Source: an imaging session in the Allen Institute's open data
# A visual cortex that begins to ring: one hour in 2,647 neurons of mouse V1

At the start of this session, a drifting grating did what one expects in primary visual cortex (V1). Activity rose, stayed up for two seconds and fell. Forty minutes later the same grating usually began by briefly quietening the cortex, and its end often left the whole imaged column pulsing between four and five times a second. The cells' message about the direction of motion still came through.

The column also proved to be finely stratified. One depth was largely shut down by fast motion, while the depths 40 µm above and below it held the richest supply of cells that preferred fast motion. All of this comes from one session in one mouse.

## The circuit and the experiment

Signals from the eye reach V1 through the thalamus, whose axons end most densely in layer 4. Layer 4 drives layers 2 and 3 above it, and layer 5 below carries much of the output to the rest of the brain. Inhibitory cells at every depth limit how many neurons respond at once.

A four-month-old male mouse carried the fast calcium indicator jGCaMP8s, concentrated in the cell bodies of excitatory and inhibitory neurons alike. Eight stacked planes, each 400 µm square, were imaged 10.7 times a second at depths from 50 to 320 µm. The focus drifted by 6–9 µm over the hour, about half a cell body. Activity is given as ΔF/F, the percentage rise of fluorescence above baseline. Cell bodies were sparse at 50 µm, smallest and most crowded at 240–280 µm, and larger again at 320 µm. My guess is that the planes at 200–280 µm span layer 4 and its borders, and that the deepest touches layer 5. These depths are shallow for those layers, and no anatomy confirms the assignment.

The head-fixed mouse stood on a running disc and watched passively as gratings drifted in eight directions, for two seconds each, with one second of grey between them. A 14-minute block varied contrast from 5 to 80% at a drift rate of 1 Hz. A second block varied the drift rate from 1 to 15 Hz at 80% contrast. Six minutes of grey followed, and then both blocks were repeated. Of 1,120 trials, 28 were blanks. No running or pupil measurements were available, so every statement about arousal is an inference.

## A rhythm grows over the hour

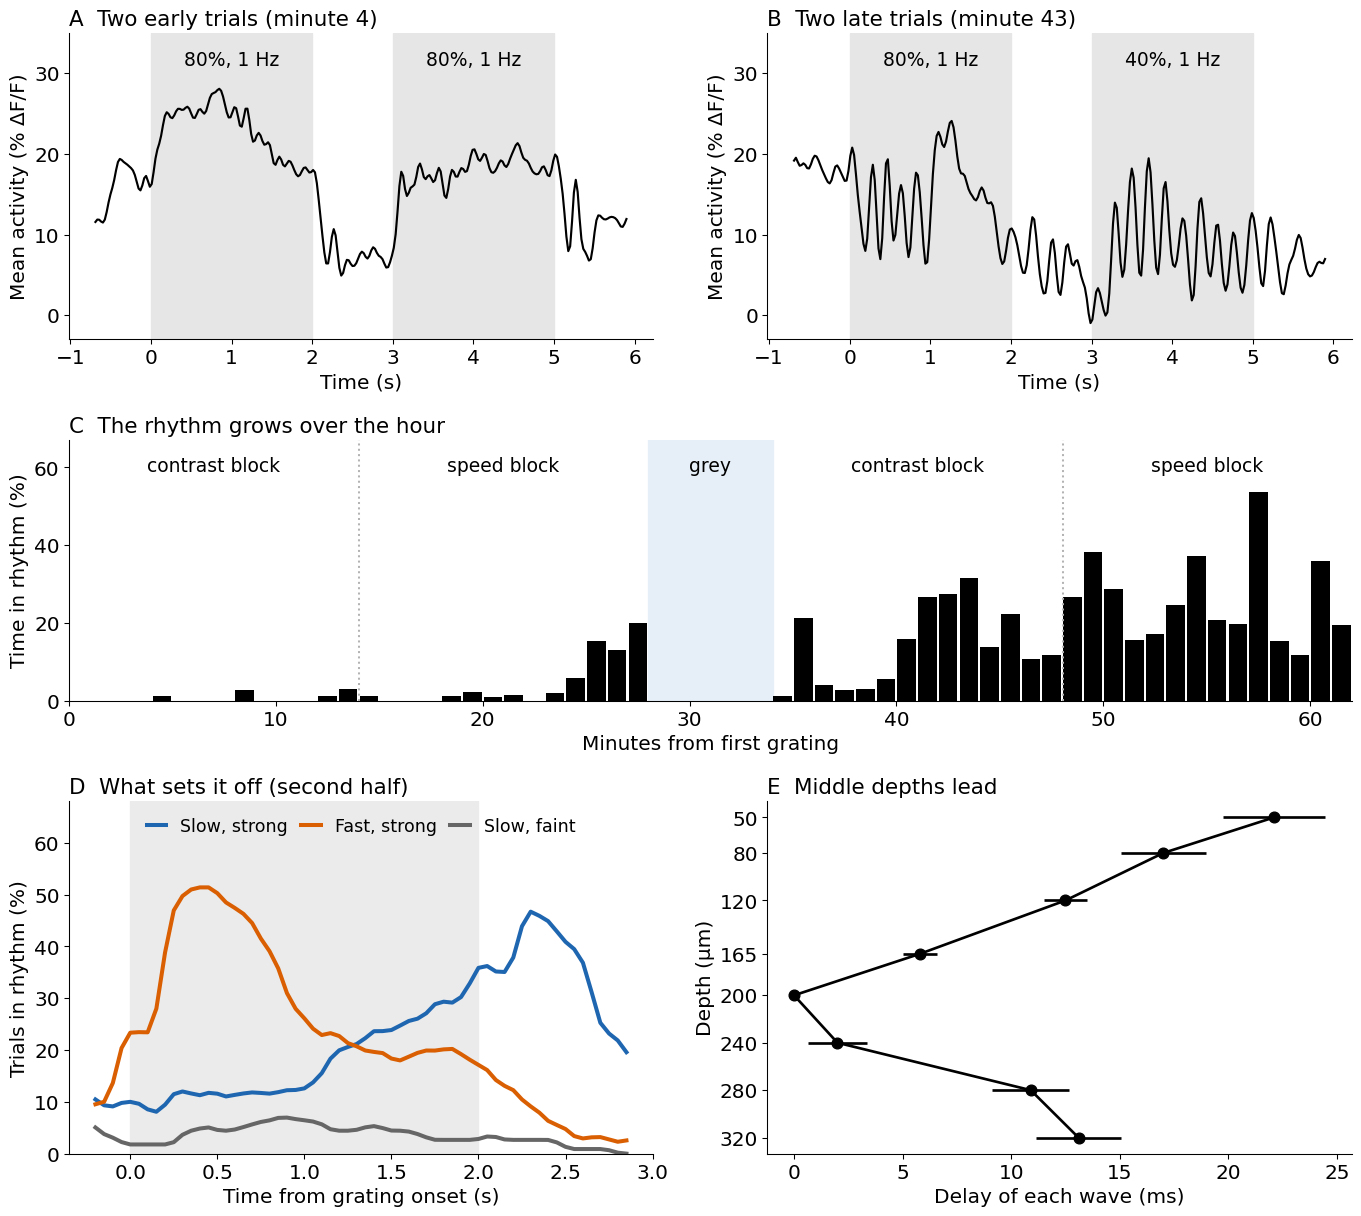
The population produced 323 bouts of rhythm, each a run of at least three large waves in the mean activity of the four deeper planes (panels A and B show unusually clear early and late trials). The median frequency was 4.6 Hz. A typical bout lasted 0.9 seconds, and the longest 3.8 seconds. Bouts filled 0.6% of the first block, then 4.5%, 14% and 26% of the next three (panel C). The 80%, 1 Hz grating appeared in every block. It was accompanied by a bout on 2 of 61 trials in the first block and 27 of 50 in the last.

Visual stimulation set the rhythm off. No full-sized bout occurred in the six minutes of grey, and faint gratings rarely produced one. For strong gratings, the timing depended on speed (panel D). In the second half of the session, fast gratings of 8 or 15 Hz had the cortex ringing just after their onset on 49% of trials, but just after their end on only 5%. Slow gratings did the reverse, with 11% after onset and 40% after the end. The circuit kept its own tempo: across a fifteenfold range of drift rates, the median frequency stayed between 4.3 and 5.4 Hz.

The two triggers have something in common. The start of a fast grating and the end of a slow one are both moments when average cortical activity drops sharply. Other work has tied a 3–5 Hz rhythm in mouse V1 to the loop between thalamus and cortex (Nestvogel and McCormick, 2022), and thalamic cells are known to fire rebound bursts after being inhibited. A plausible mechanism is that a sudden loss of drive tips this loop into cycles of silence and rebound. It cannot be the whole story. Some bouts began in the middle of a slow grating, and in the last block slow gratings opened with about as deep a dip as fast ones, yet rang at onset only a third as often.

Why the rhythm grew is open. Familiar stimuli are known to evoke 5 Hz oscillations in V1 (Gao and colleagues, 2021). A 3–6 Hz rhythm is also prominent in mice that are simply sitting still, where it often follows the end of a stimulus (Senzai and colleagues, 2019). Here the growth came in fits and starts, with long lulls, which looks more like a changing state than steady learning.

## The waves come first at middle depth

Nearly the whole column took part. The signal of 99% of cells was locked to the rhythm, and almost all rose and fell together. The waves grew with depth, from about 5% ΔF/F between trough and peak near the surface to 13% at 320 µm.

The largest waves were not the earliest. On average, cells at 200 and 240 µm led, within 2 ms of each other (panel E above). Cells at 120 µm followed 12 ms later and those at 50 µm 22 ms later. The two deepest planes lagged by 11 and 13 ms. This is the order expected if each wave enters through the thalamic input layer and spreads up and down, and electrical recordings find the rhythm strongest in layer 4 (Senzai and colleagues, 2019). Delays this small depend on knowing exactly when each plane was scanned, however, and differences in calcium handling between cells could contribute.

Movement of the brain is an unlikely source. It should brighten some cells and dim others, whatever they are firing. Instead, a tuned cell's waves were several times larger during its preferred grating than during one at right angles. Stray light from surrounding tissue is not enough either: with that signal subtracted in full, 96% of cells still moved in step with the population, and 82% did so significantly.

## Responses shrink, but the direction code holds

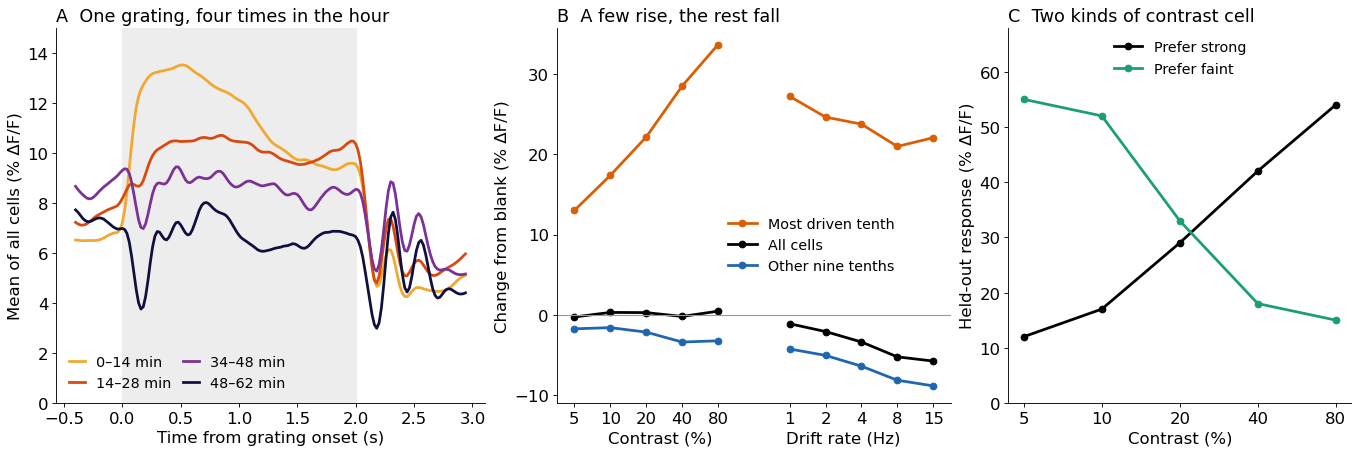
The population's first answer to one unchanging grating reversed during the hour (panel A). About 170 ms after onset, mean activity had risen by 6.1 points of ΔF/F in the first block. In the last block it had briefly fallen by 3.7 points. Cells of unchanged resting brightness showed the same reversal, so fading or drifting focus does not explain it.

Tuned cells weakened too. Direction influenced 93% of all cells, and it explained over a quarter of the trial-to-trial variance in 895, which I call strongly tuned. Their response to the preferred direction fell from 55% ΔF/F in the first block to 35% in the last, and from 49% to 31% in those of steady brightness. Comparable late trials gave responses a fifth to a quarter smaller with a bout than without one, in the direction reported by intracellular recordings (Einstein and colleagues, 2017). Yet bouts accounted for little of the decline, because responses on trials without them fell almost as far, to 37%. Slow adaptation or falling arousal may lower the gain and favour the rhythm at the same time.

The direction of a strong, slow grating remained easy to read on held-out trials, where chance was 12.5%. Ten random cells gave the right answer 58% of the time, 40 cells 90%, and 80 cells 97%. Eight well-chosen cells, one for each direction, reached 98%. A readout learned from the whole population in the first half of the session scored 99% in the second. On trials with much rhythm it scored 98%, against 100% without. Smaller readouts did pay a price. With 80 cells, accuracy for the 80%, 1 Hz grating fell from 91% without rhythm to 80% with it, a gap that halved when the readout was learned from late trials. Fast gratings showed no such loss.

The rhythm thus changes the timing and strength of firing more than which cells fire. That protects a reader that averages many cells over two seconds, though one that must decide within a single trough might fare worse.

## Contrast changes which cells are active

Over the session as a whole, a sixteenfold rise in contrast barely changed total activity. The mean of all cells stayed between 9.4 and 10.1% ΔF/F, compared with 9.7% on blank trials. Beneath that flat average, the tenth of cells most driven by a given grating climbed from 13 to 34 points above their blank level. The other nine tenths sank from 2 to 3 points below it (panel B above). Shared inhibition that grows with the input could produce this, but the flatness also owes something to opposite trends cancelling. Contrast raised the mean by about a sixth in the first contrast block and lowered it by about a twelfth in the second. It raised activity by a quarter in the top four planes and lowered it slightly at 240–280 µm.

Thirty percent of cells responded significantly more to strong than to faint gratings of their best direction. Another 82 cells, or 3%, were excited by faint gratings and lost that response as contrast rose. On held-out trials the clearest of them gave 55% ΔF/F at 5% contrast and only their blank level of 15% at 80% contrast (panel C). Their best response was as large as that of the cells preferring strong gratings. Even at 5% contrast, the whole population identified direction on 86% of trials.

Cells preferring low contrast are known in V1. They have been attributed to a handover between two inhibitory types, with VIP cells active at low contrast and somatostatin cells at high contrast (Millman and colleagues, 2020). That study found them most often in layers 2 and 3. Here they were rare in the top three planes and commonest at 200 µm, where they made up 6% of cells.

## Direction is sharpest in a middle band

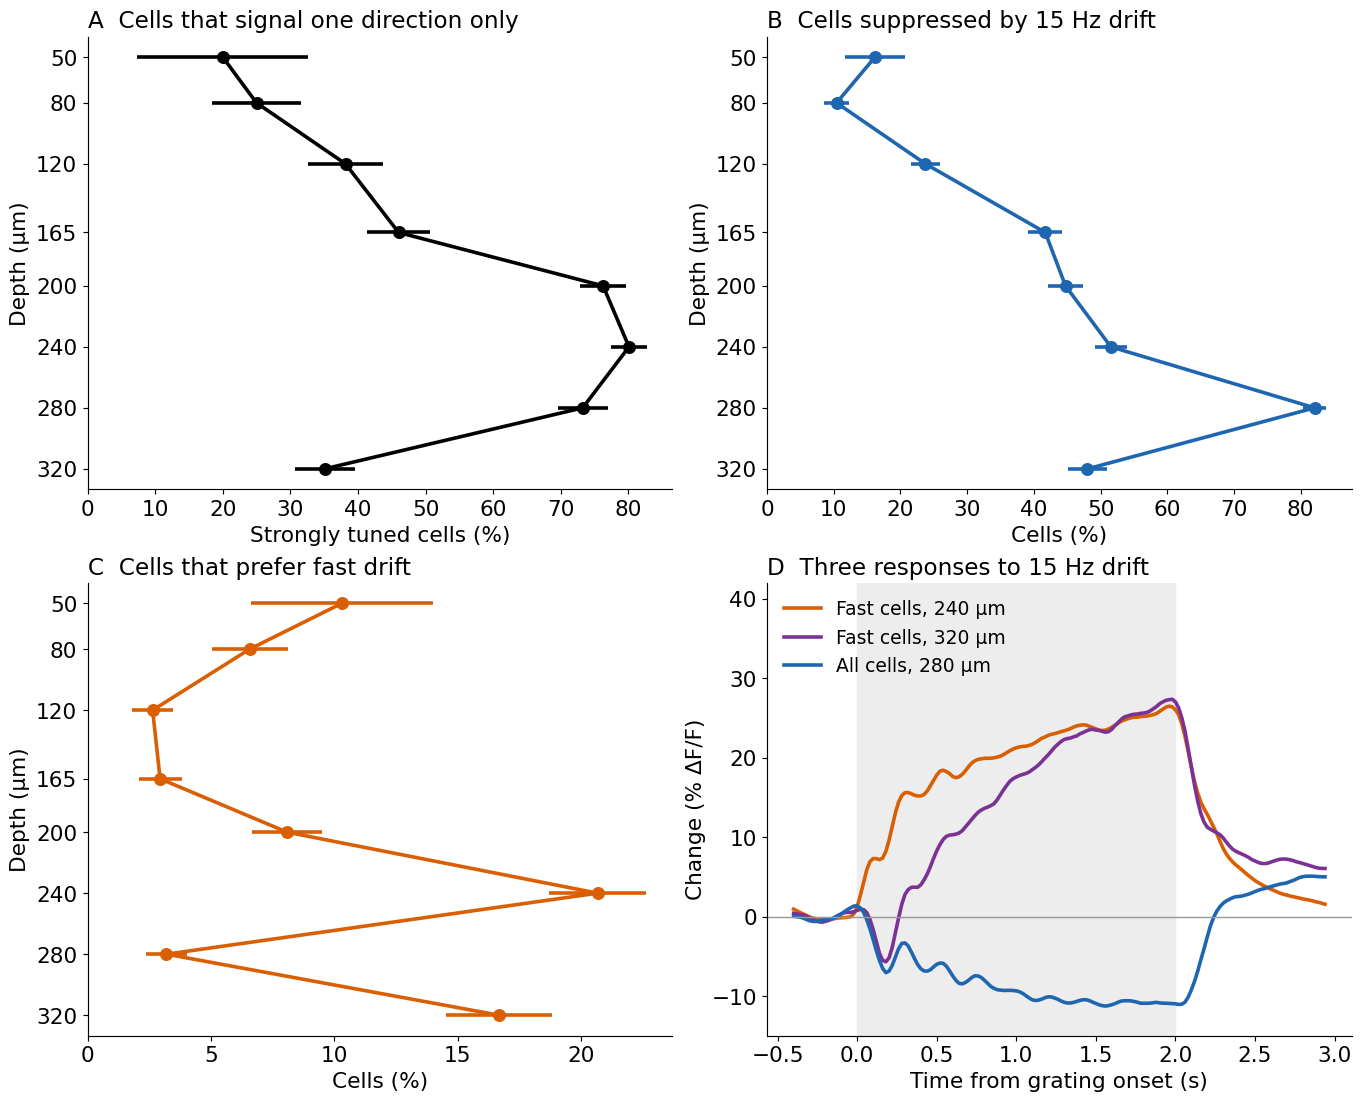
A cell can signal the orientation of the stripes, responding to both directions of drift, or it can signal one direction only. I count a cell as one-way if its response to the opposite direction was less than a third of its preferred response, both measured from its activity during gratings at right angles. Among strongly tuned cells, 77% were one-way at 200–280 µm. The figure was 32% at 120 µm and above, and 35% at 320 µm (panel A). The band appeared in both halves of the session. It remained, somewhat less sharply, when weakly tuned cells were included. Forty cells at 240 µm identified direction on 95% of trials, whereas forty at 80 µm managed 68%. One-way cells are not the only reason, since forty at 320 µm reached 90%.

Selectivity for direction therefore did not sharpen with distance from the presumed input layer. Layer 4 cells are known to build it by combining thalamic inputs with different timing (Lien and Scanziani, 2018), and some thalamic axons arrive in the middle layers already selective (Zhuang and colleagues, 2021). My guess is that cells above and below pool middle-layer partners that share an orientation but prefer opposite directions. They would keep the axis of motion and lose part of its sign.

## Fast motion splits neighbouring depths

Fast gratings mostly turned this cortex down. At 15 Hz, mean activity was 3.9% ΔF/F, less than half its blank level. Significant suppression appeared in 45% of cells and excitation, averaged over directions, in 10%. Suppression peaked sharply at 280 µm, where it affected 82% of cells (panel B above). That depth was unusually active on blank trials, and against the long grey period the figure was 68%. With the surrounding tissue's signal fully subtracted, about a third of all cells and two thirds at 280 µm were suppressed. Either way, the peak stayed in place.

Cells that preferred fast drift to slow lay on either side of this suppressed sheet (panel C). They made up 21% of cells at 240 µm, 3% at 280 µm and 17% at 320 µm. Counting only those driven significantly above their blank level gave 15%, 1% and 7%. The sandwich appeared in both speed blocks and on trials free of the rhythm.

The two fast populations behaved differently (panel D). At 240 µm, cells responded promptly to a 15 Hz grating and reached half their final level in a median of 0.23 seconds. Their preferences were split evenly between 8 and 15 Hz. At 320 µm, the cells dipped on average and then climbed, taking about 0.75 seconds to reach half their final level. Most preferred 15 Hz, and their cell bodies were slightly larger than their neighbours', at 15.7 against 14.7 µm across.

The prompt cells may receive fast thalamic input directly and recruit inhibition onto the sheet below them. The slow climbers may be layer 5 output cells, since those projecting below the cortex are reported to favour high drift rates (Kim and colleagues, 2015). Both identities are guesses. The sparse response was nonetheless informative: the population identified the direction of a 15 Hz grating on 99% of trials.

## On a grey screen, two groups take turns

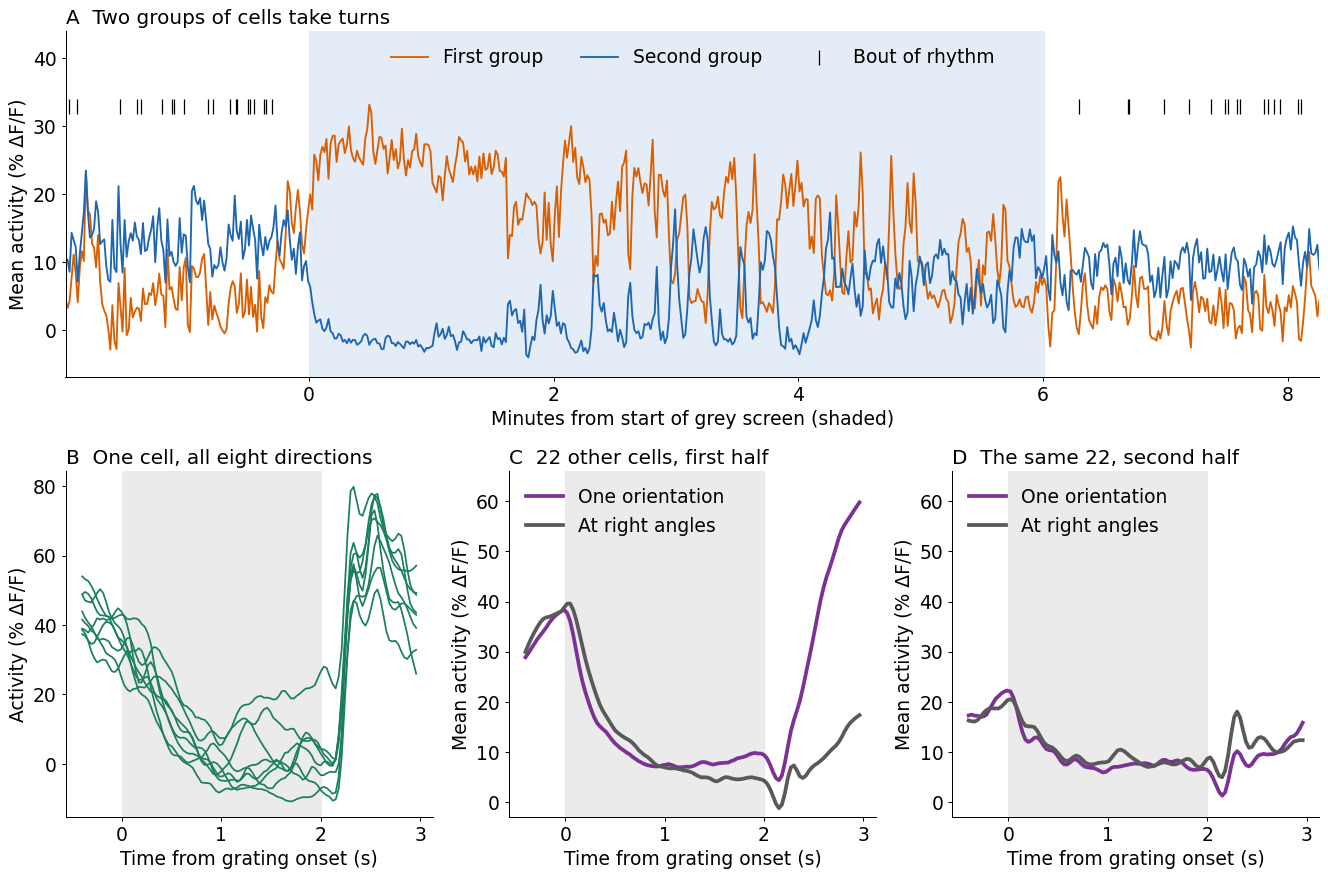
Without a stimulus, the strongest pattern was a seesaw between two groups, each about 21% of the cells (panel A). The first group stayed active for about a minute and a half, then traded places with the second every several seconds to tens of seconds. Groups defined in the first three minutes remained opposed in the last three, with a correlation of −0.69. Shifts of focus may affect which group a cell joins, but cells of steady brightness were just as opposed.

Opposed populations of this kind follow arousal in other recordings (Stringer and colleagues, 2019), and my guess is that the first group marks the alert or moving mouse. It switched on some ten seconds before the gratings stopped, and the bouts ceased at about the same time, so a change of state may have helped keep the grey period free of them. In the second half of the session, rhythm filled 14% of the time just after the fifth of trials most tilted towards this group, against 22% after the rest. The link is statistically marginal, and others have found the rhythm at both high and low arousal (Einstein and colleagues, 2017).

Spontaneous activity carried only a faint trace of the visual code. Strongly tuned cells with the same preferred direction had a mean correlation of 0.033, against 0.013 for those with preferences at right angles, as expected if similar cells are preferentially connected. The patterns that distinguish directions held just 1–2% of spontaneous variance, against 0.4% by chance. Correlations on grey resembled the cells' shared trial-to-trial fluctuations during gratings (correlation across pairs 0.38) much more than their shared tuning (0.07). This separation may be one reason why the direction code withstands such large changes in activity.

## A few cells answer when the grating ends

Thirteen cells surged when a strong, slow grating disappeared, just as most of the population fell. Ten of them lay at 165 µm or shallower. One of the clearest was suppressed by all eight directions, to 3% ΔF/F, and then jumped to about 50%, twice its blank level though no higher than on the long grey screen (panel B above). Such cells behave like VIP interneurons, which strong gratings are known to suppress, but nothing here identifies their type.

Another 22 cells, ten of them at 280 µm, were stranger (panel C). They were suppressed during slow, strong gratings, yet in the first half of the session their activity afterwards depended on what had been shown. They averaged 47% ΔF/F after one orientation, drifting either way, and 11% after the orientation at right angles, a difference that persisted on held-out trials. The clearest gave 113% against 11%. Twenty of the 22 favoured the same orientation. Their blank level was 41%, so most of the difference was a failure to recover after the other orientation. Lingering orientation-tuned inhibition or adaptation would produce this behaviour.

The effect faded about 24 minutes in, around the time the rhythm first became common, and was absent in the second half (panel D). Cells of steady or rising brightness lost it too, which points to a change in the cortex or the animal rather than in focus. Until then, for at least a second, these cells reported the orientation of something that was no longer on the screen.

